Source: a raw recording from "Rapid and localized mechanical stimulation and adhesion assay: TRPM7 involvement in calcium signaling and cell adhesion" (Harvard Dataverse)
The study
The authors vibrate the gel beside single human umbilical vein endothelial cells (HUVECs) with a glass probe and record intracellular calcium. One series varies the gel coating to change adhesion; another compares TRPM7 siRNA with non-targeting siRNA.

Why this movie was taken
It is one of many recordings in the coating series, collected to compare full, low and no fibronectin; it was not chosen for what it shows. This 20 kPa polyacrylamide gel got 5% of the normal fibronectin and no crosslinker; no siRNA. Left: DIC. Right: same field, YPet/ECFP ratio of the Cameleon calcium sensor (higher = more calcium), log scale: blue <=1.5, cyan 2.0, green 2.7, yellow 3.7, red >=5. Brightness follows sensor fluorescence; colour in dim areas is unreliable. 40x widefield, 37 C; pixel size not recorded (about 0.4 µm, inferred). The 19 frames are uneven, at 0, 30, 60, 90, 120, 216, 220, 226, 234, 241, 250, 259, 268, 277, 307, 337, 367, 397 and 427 s. The stimulus fell in the 120-216 s pause (between frames 5 and 6): probe set about 6 µm from the cell edge, vibrated briefly (about 207 Hz) and lifted. The vibration is not filmed and the probe position and exact stimulus time are not given. No bleach or drift correction.

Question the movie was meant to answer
Does the calcium ratio of a cell on a low-fibronectin gel differ before and after the vibration, and if so where and for how long?

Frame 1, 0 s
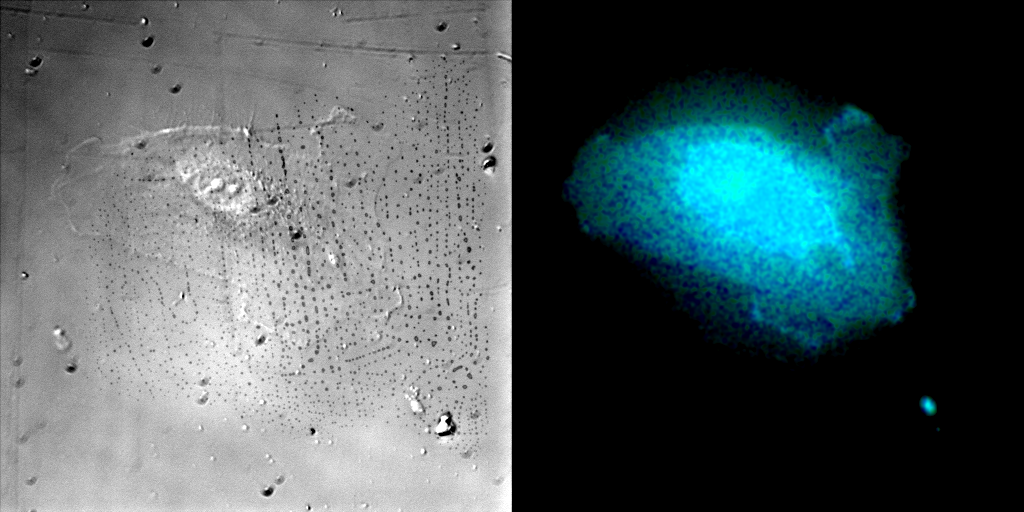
This lone endothelial cell is at rest, pumping calcium out of its cytosol as fast as it leaks in. HUVECs normally line a vessel and feel blood flow and wall stretch. Integrins grip fibronectin and link it to the actin cytoskeleton, and force on these contacts can open calcium-permeable channels such as TRPM7, a candidate in this study. In endothelial cells generally, calcium entry can also trigger release from the ER through IP3 receptors, until SERCA and plasma-membrane pumps restore the low level. Cameleon reports this because calcium-bound calmodulin wraps its M13 peptide, bringing ECFP and YPet together and raising FRET.

Vibrating the gel will pull on the cell from below, and sparse fibronectin should leave fewer anchors to carry that force. Even so, the cell has spread broadly, with a nucleus containing prominent nucleoli, granular organelles around it, thin lamellae and folded, ruffle-like margins. Fine fibres along one edge are probably retraction fibres, suggesting that it still holds the gel there.

The ratio is near 2 throughout the thick cell body, with no hot spot or wave. The slightly higher value over the nuclear region is small, and the speckled thin periphery is too dim to establish a calcium gradient. One frame cannot show whether this baseline is steady.

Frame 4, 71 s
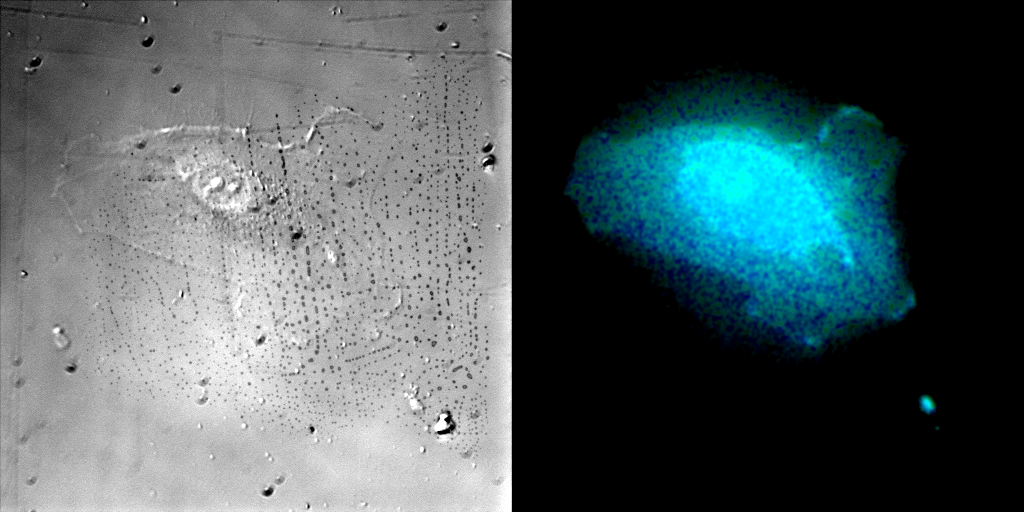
The cell holds its resting calcium level while its thin margins keep remodelling. By this fourth frame, 90 s on the recorded schedule, the ratio is still near 2 across the thick cell body. It shows no progressive rise, wave or local transient, so calcium leak and pumping appear balanced at this sampling rate. The slight nuclear excess also persists, so it is not a passing signal, though it need not mean more calcium there.

The lamella beyond the nucleus reorganises most: its compact fold opens over successive frames into a long, arched ridge, while the opposite thin margin becomes more angular. Actin polymerisation probably pushes the membrane forward, while actomyosin tension and weak attachment let it lift and fold. Sparse fibronectin could favour this, but well-attached endothelial cells also ruffle. The folds stand out in Cameleon fluorescence probably because they are thicker and hold more sensor, without a clear ratio rise. This edge activity therefore proceeds before vibration without a detectable global calcium change.

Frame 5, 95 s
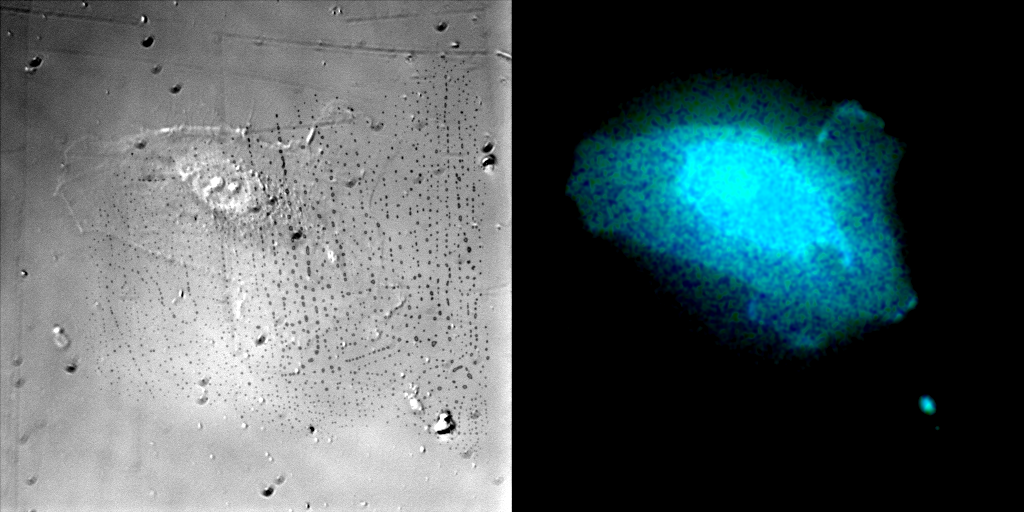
The cell reaches the end of its resting record with calcium still balanced. In this fifth frame, 120 s on the recorded schedule and the last before vibration, the ratio stays near 2 across the thick body, with no wave or local transient. The faintly higher nuclear value is within the small differences seen so far. Five frames at 30 s spacing give a steady baseline, though a brief calcium flicker between frames would have been missed.

The arched ruffle beyond the nucleus is now subsiding. Its long ridge has mostly lost its relief in DIC, leaving one short, steep segment, and its Cameleon signal is broader and dimmer, while the cell's outline there hardly moves. The actin-filled fold has probably settled back into the lamella as its filaments disassembled, rather than pulling the edge inward. The small fold at the opposite margin also softens. Ruffles thus rise and fall within about a minute, so similar edge changes after vibration would not by themselves show a response.

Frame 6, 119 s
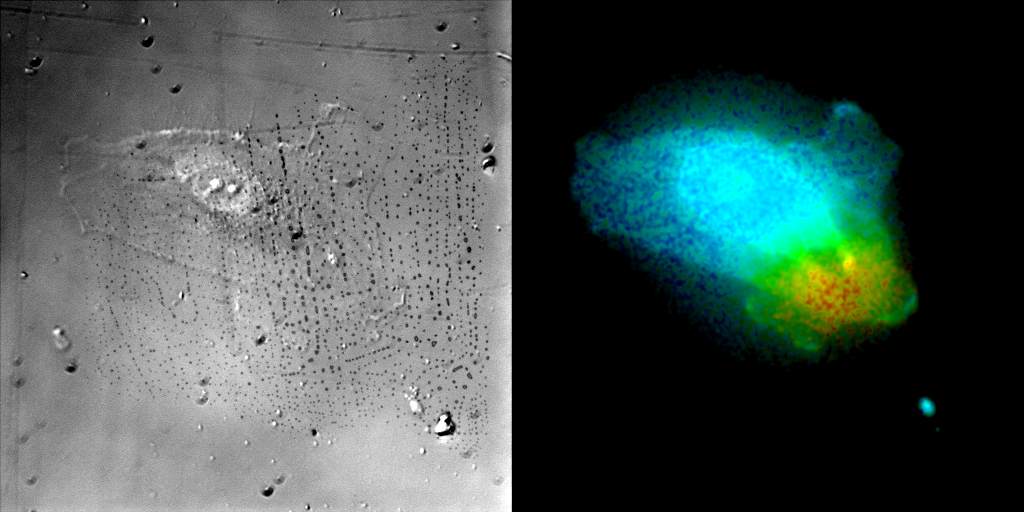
The cell now carries a strong calcium rise confined to the end of its body away from the nucleus, while the rest stays near rest. In this first frame after vibration, 216 s on the recorded schedule, Cameleon's ratio reaches about 4 inside that lobe but only about 2.6 at its outer tip, and it grades down to 2.0 over the nucleus. After the quiet baseline, the vibration is the likely cause, though onset was missed. A spontaneous event is possible: another low-fibronectin cell in this series showed a brief local rise at one tip before its own vibration.

Calcium has probably entered through force-opened channels where the gel pulled hardest. In a related gel-vibration study, EGTA abolished the response in most HUVECs, whereas depleting ER stores or blocking phospholipase C left mostly local responses [PMC3203865]. A local rise therefore need not involve IP3-receptor release, though it may. Buffering and pumping would limit its spread, but this frame cannot distinguish a held gradient from a wave just starting. The lobe shows no gross retraction or blebbing in DIC, which argues against major damage but not a small membrane leak. Sparse fibronectin has probably not prevented a response, and the modest ruffle changes match earlier edge activity.

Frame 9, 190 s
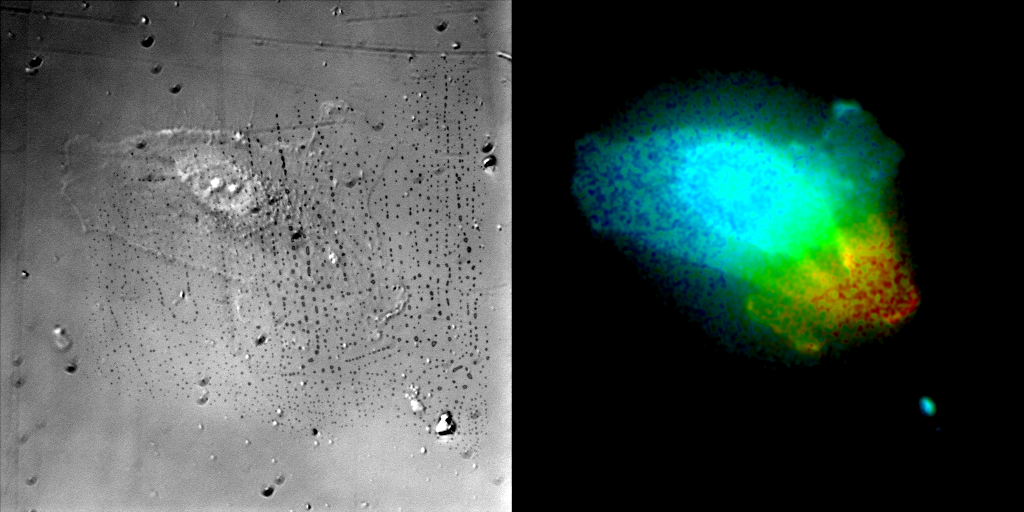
The calcium rise fills the far lobe and then stalls as a steep gradient instead of sweeping through the cell. On the recorded schedule this takes only 18 s (216 to 234 s). The ratio was first highest inside the lobe, about 4, with the tip's rim near 2.6. Within 4 s that rim also reached about 4 and the edge of the high zone moved roughly 7 µm toward the nucleus (by the inferred pixel size), so the previous frame caught calcium still spreading. The thick body between lobe and nucleus peaked near 2.4 at 226 s and was already easing by 234 s, while the nucleus itself stayed at 2.0. The peak settled at the outer tip, near 4.7, as the inner lobe eased from 4.1 to 3.9.

This early inner peak weakens the idea that calcium came only through channels at the edge: entry through the basal membrane or IP3-receptor release could start it there. Continued entry or weaker clearance probably sustains the tip, while SERCA, surface pumps and buffers limit spread toward the nucleus. A full regenerative wave now looks unlikely. The lobe stays spread without retracting, so this calcium has not yet triggered visible contraction.

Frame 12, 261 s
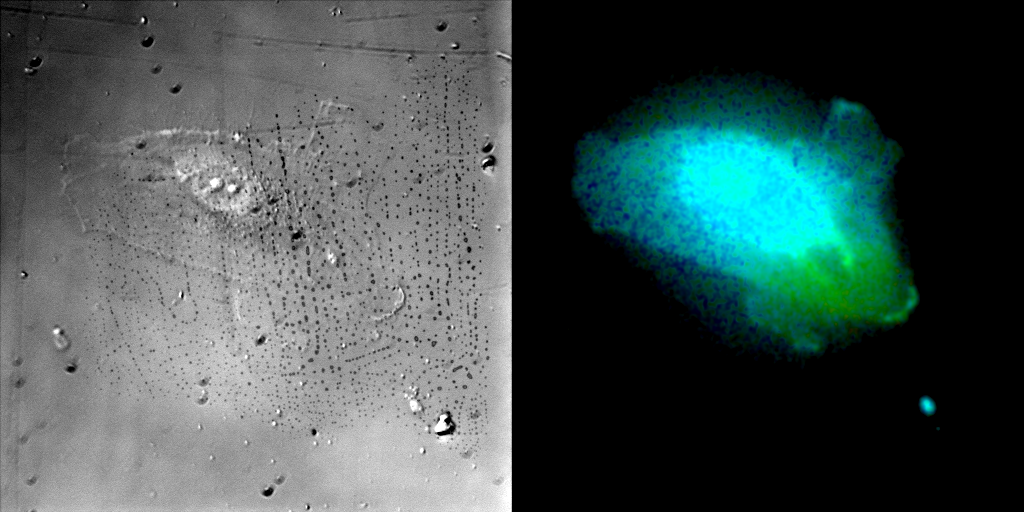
The cell now clears the calcium faster than it enters, so the local transient collapses where it arose. From 234 to 259 s on the recorded schedule, Cameleon's ratio in the far lobe falls steadily from about 4 to 5 to roughly 2.5, still above baseline. The high zone withdraws from its nuclear side and sides toward the tip; finally the tip's ruffle itself drops slightly below the inner lobe.

The entry or release has therefore probably stopped or weakened, while SERCA and surface pumps remove the load. Surface pumps could empty the thin ruffle quickly because it has much membrane for its volume. This recovery weakens the earlier suggestion of sustained entry at the tip, and any membrane leak must have been small or resealed. The nucleus creeps up slightly at most, so most calcium did not simply move there.

In DIC the tip's fold sharpens into an arched ridge without retraction. Calcium-driven actin could contribute, but the cell made similar ruffles before vibration.

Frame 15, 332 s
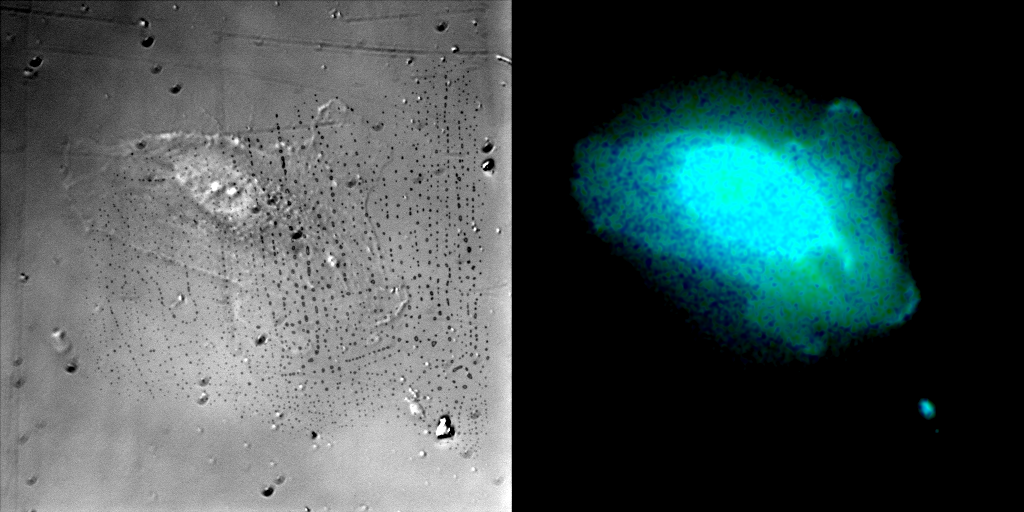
The cell has almost finished restoring its resting calcium, and the outer lobe recovers before the inner lobe. From 259 to 307 s on the recorded schedule, Cameleon's ratio falls to near 2 at the tip's ruffle first. The last excess, about 2.5, shrinks into the inner lobe beside the thick body, then fades to just above 2. The decline is slower than before, as expected when pumps work at lower calcium.

This inward retreat supports surface pumps emptying the thin rim fastest. The inner lobe, where the ratio was highest in the first post-vibration frame, may clear later because it is thicker, or because the ER or mitochondria there slowly return calcium. The nuclear region keeps only its small excess, and no second transient appears, so the response remained local.

In DIC the tip's arched ridge breaks into softer folds while the outline holds. Its subsiding alongside calcium could be coincidence, since the resting cell's ruffle did the same.

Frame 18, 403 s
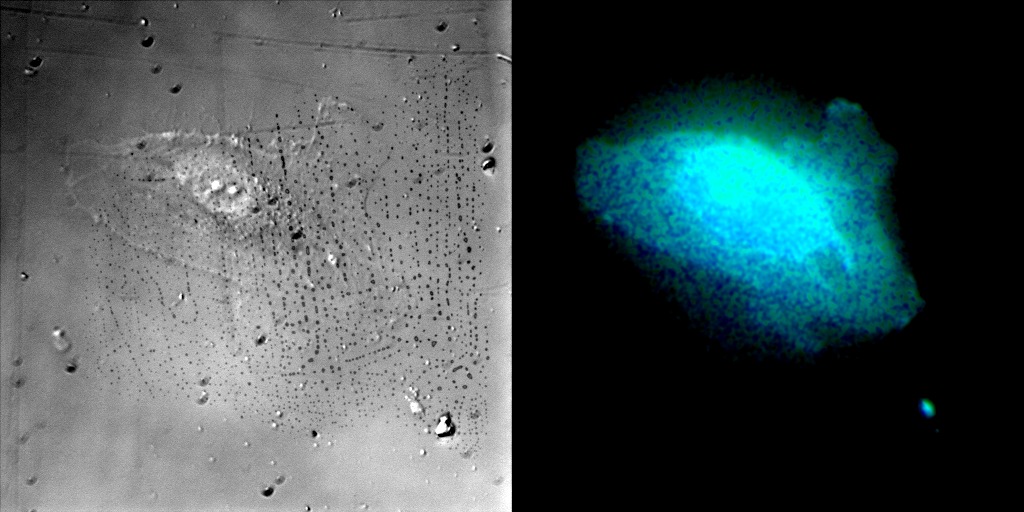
The cell finishes clearing the transient and returns to rest, while one corner of its far margin begins to pull in. From 307 to 397 s on the recorded schedule, the last excess in the inner lobe fades over the first two frames. By 367 s the lobe matches its surroundings near 2, about 150 s after the rise was first seen. No second rise follows, so pumping again balances leak, and any calcium returned by stores is too slow to detect.

By the last frame the lobe and the flank of the thick body sit at about 1.9, the same value they held before vibration, and the small nuclear excess persists. Clearance therefore stops at the resting level, with no sign that calmodulin-activated surface pumps overshoot it.

The tip's folds flatten in DIC and their Cameleon signal dims, while the side lamella raises a small looped fold. Beyond the nucleus, on the margin farthest from the lobe, one corner retracts by about 5 µm (by the inferred pixel size) while the upper part of that margin stays put. A few weak contacts on sparse fibronectin have probably let go there. Calcium is at rest in that corner, so a local calcium rise is unlikely to drive it.

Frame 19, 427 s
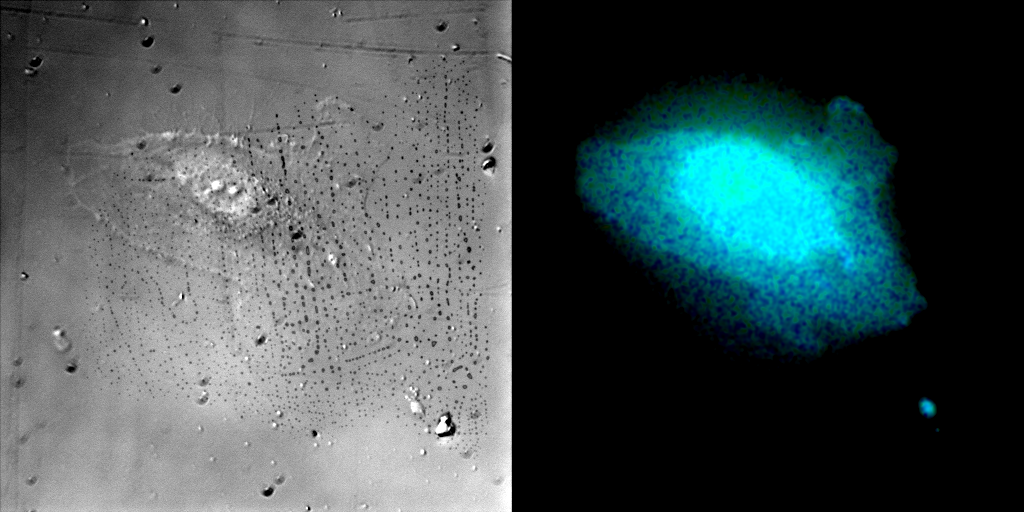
The cell stays at rest, holding its calcium at the pre-vibration level for at least a minute after the far lobe matched its surroundings. In the last frame, 427 s on the recorded schedule, Cameleon's ratio is again near 2 across the thick body and about 1.9 in the lobe, with no second transient and the same small nuclear excess. The balance of leak and pumping has thus been restored without a lasting offset in the lobe.

The edges remain active at this resting calcium. The small looped fold on the side lamella opens out, the lobe's tip extends slightly as a thin point, and the corner beyond the nucleus creeps in by another 2 µm or so. The cell otherwise stays spread. This resembles slow local detachment at one end rather than a contraction of the whole cell.

This cell thus made one local, reversible calcium response, probably to the vibration, despite sparse fibronectin. One cell cannot show whether more fibronectin would have strengthened it, or whether TRPM7 carried the calcium.

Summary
A resting endothelial cell keeps cytosolic calcium low by balancing leak with pumping. Force on its surface or integrin contacts can open channels, and ER release may add to the entry. From 0 to 120 s Cameleon's ratio stayed near 2 while ruffles rose and fell, so edge remodelling needed no global calcium rise. By 216 s, after vibration, the inside of the lobe far from the nucleus had reached about 4. Calcium then filled the rim, and by 234 s it peaked near 4.7 at the tip. The body between lobe and nucleus rose only to about 2.4 and the nucleus stayed near 2.0, probably through buffering and uptake. From 234 to 259 s the lobe fell to about 2.5 as pumping overtook supply. The outer rim recovered first, near 2 by 307 s, and the inner lobe matched its surroundings by 367 s. The cell then rested at its original ratio until 427 s. The lobe stayed spread without blebbing or retraction, but one corner of the opposite end pulled in late. Sparse fibronectin thus did not prevent spreading or, probably, a strong local response.

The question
Yes, the ratio differs, but the movie answers only partly. Location is clear: the five frames at 0 to 120 s are near 2 throughout, whereas those at 216 to 234 s show roughly a doubling in the far lobe, with little change over the nucleus. Frames at 241 to 337 s show recovery, and those at 367 to 427 s show rest. The excess lasted at least about 120 s (216 to 337 s) and less than about 250 s, because its onset lies in the unfilmed pause. Timing favours vibration as the cause, and five other vibrated cells from the series also showed rises in the first frames after their pause. But there is no sham control, the probe position is unknown, and one of those cells had a brief local rise at a tip before vibration. One cell cannot show an effect of fibronectin. Two other low-fibronectin cells also responded locally, while of two fully coated cells one responded locally and one throughout. In an earlier study with a related device, 80% of fully coated HUVECs responded globally [PMC3203865].

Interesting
1. The calcium rise stalls short of the nucleus. Weak regenerative release, strong buffering or ER uptake could confine it. In the earlier study, depleting ER stores or blocking phospholipase C made most responses local [PMC3203865], so failed ER amplification is a reasonable guess. I am confident in the stall, not the mechanism. Fast imaging with IP3-receptor or SERCA blockers, against calcium-free medium, would separate these.

2. The high zone starts inside the lobe and moves to the tip, yet the tip, which peaks last, falls faster: its excess halves in about 13 s after 234 s, against about 20 s in the inner lobe. Entry could be basal, and thin rims could empty faster through surface pumps, which are more active at the front of migrating cells [PMC4421034]. The order is clear; the cause is a guess. Thickness maps, surface-pump inhibition, and ER and mitochondrial calcium sensors could test it.

3. One corner of the margin farthest from the lobe retracts by roughly 12 µm over the movie (by the inferred pixel size), more than half of it after 307 s, while the rest of that margin moves little and the lobe's tip extends slightly. In migrating cells, local calcium pulses can activate myosin and drive retraction [PMC4421034], but here the calcium-loaded lobe did not retract and the corner moved at resting calcium. The inward shift also began before vibration, so I have low confidence in a link; weak anchorage is simpler. Longer tracking with actin and traction imaging, against sham-treated cells, would test it.

